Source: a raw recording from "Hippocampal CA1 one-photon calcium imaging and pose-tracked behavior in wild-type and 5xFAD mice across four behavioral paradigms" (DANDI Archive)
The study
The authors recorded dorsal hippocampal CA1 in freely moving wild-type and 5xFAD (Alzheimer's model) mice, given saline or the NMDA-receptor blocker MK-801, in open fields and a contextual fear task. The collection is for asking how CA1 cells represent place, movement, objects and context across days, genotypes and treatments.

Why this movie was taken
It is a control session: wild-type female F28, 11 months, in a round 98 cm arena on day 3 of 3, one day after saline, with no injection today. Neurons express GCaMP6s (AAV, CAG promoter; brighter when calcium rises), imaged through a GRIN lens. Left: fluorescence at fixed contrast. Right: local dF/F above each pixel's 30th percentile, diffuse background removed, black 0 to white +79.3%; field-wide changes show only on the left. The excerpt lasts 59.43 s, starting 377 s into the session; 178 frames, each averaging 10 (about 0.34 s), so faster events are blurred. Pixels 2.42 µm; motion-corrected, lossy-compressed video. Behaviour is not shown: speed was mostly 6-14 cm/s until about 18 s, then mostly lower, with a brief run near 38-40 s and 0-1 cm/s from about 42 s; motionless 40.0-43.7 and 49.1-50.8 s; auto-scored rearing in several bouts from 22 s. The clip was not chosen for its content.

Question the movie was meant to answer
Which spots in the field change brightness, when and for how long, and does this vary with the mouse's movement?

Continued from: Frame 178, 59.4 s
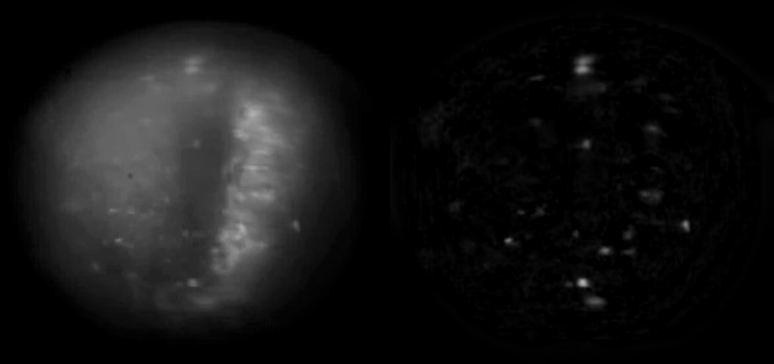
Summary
CA1 neurons fire in bursts that admit calcium. GCaMP6s reports each burst as a quick rise followed by slow clearance, so the active set shows which cells fired over the last few seconds. Here, a sparse, changing ensemble was active throughout. During walking (0-18 s), cells replaced one another on both sides of the dark band, with a staggered ensemble along the flank's edge peaking at 14.4-14.8 s. Around the slowdown new cells joined (18-21 s), then recruitment lulled briefly near 23 s and resumed at 24-25 s. A lower flank-edge cell fired very strongly during the brief run, by 39.6 s. New bursts continued in immobility at 40-43 s and 49-50.4 s, with a quieter spell between (46-48.7 s). Two adjoining signals beyond the band's end peaked near 58.8 s. None of the strongest cells at 0 s was among the strongest at 59.4 s. Many may be place cells, but the movie cannot show this.

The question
Mostly answered for the spots, partly for movement. Compact spots on both flanks rise within one to a few frames and typically lose half their signal in about 2-3 s, staying raised longer through refiring, slow decay or display clipping. Compare 0.0, 12.1, 23.5, 40.3 and 59.4 s. Activity does vary with movement. New rises were about twice as frequent at 6 cm/s or more as below it (roughly 8.5 against 4 per 2 s). The raw diffuse glow was about 13% higher then, rising with the bouts near 26-28 s and 36-40 s and falling after the stop at 40 s. The link survives removal of the slow decline across the clip, but only weakly, with 30 time bins. A second wild-type mouse also glowed brighter when it began to walk; a third showed a weaker trend. Neuropil activity could explain the glow, but tissue shift is not excluded, and other work found higher CA1 pyramidal firing in immobility (PMC12517686). Locomotion is not required: cells also fired at about 1 cm/s (24-25 s) and motionless (40-43 s and 50.4 s). Which cells fire is not set by speed alone, and position is unknown. Averaged frames hide fast events, refocusing may alter blurred spots, and rearing is scored even during the run, so that label is doubtful.

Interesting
1. Two neighbours near the dark band's edge fired repeatedly. The edge soma fired near 8, 11.4, 20-23, 26.5, 35.6 and 39 s, then stayed silent. The compact cell about 80 µm away fired near 17, 20.5, 27.5, 37.6, 44.5 and 50.4 s, across walking, slow movement and immobility. Either may have several fields, and the compact cell may be broadly tuned or an interneuron. The recurrence is fairly certain, identity is not. Map their activity against position, speed and head direction, and label interneurons.

2. The lower flank-edge cell fired around the run, decayed, then rebounded at 49.0 s as the nearly still mouse became motionless. This could be reactivation of a recently active cell, though one rebound is weak evidence. Record ripples alongside calcium and test whether run-active cells refire in stillness above shuffled chance.

3. Adjacent cells sometimes rose together (4.0-4.4 s) but often kept separate timing (26-28 s, 53.4 s, 56.1 s). Separate timing is well supported, whereas co-activity could be chance or signal overlap. In two-photon recordings CA1 place cells showed no local clustering by field position (PMC12933062), so shared place tuning is an unlikely general cause. Distance-dependent correlations within periods of stillness would test for other shared input.

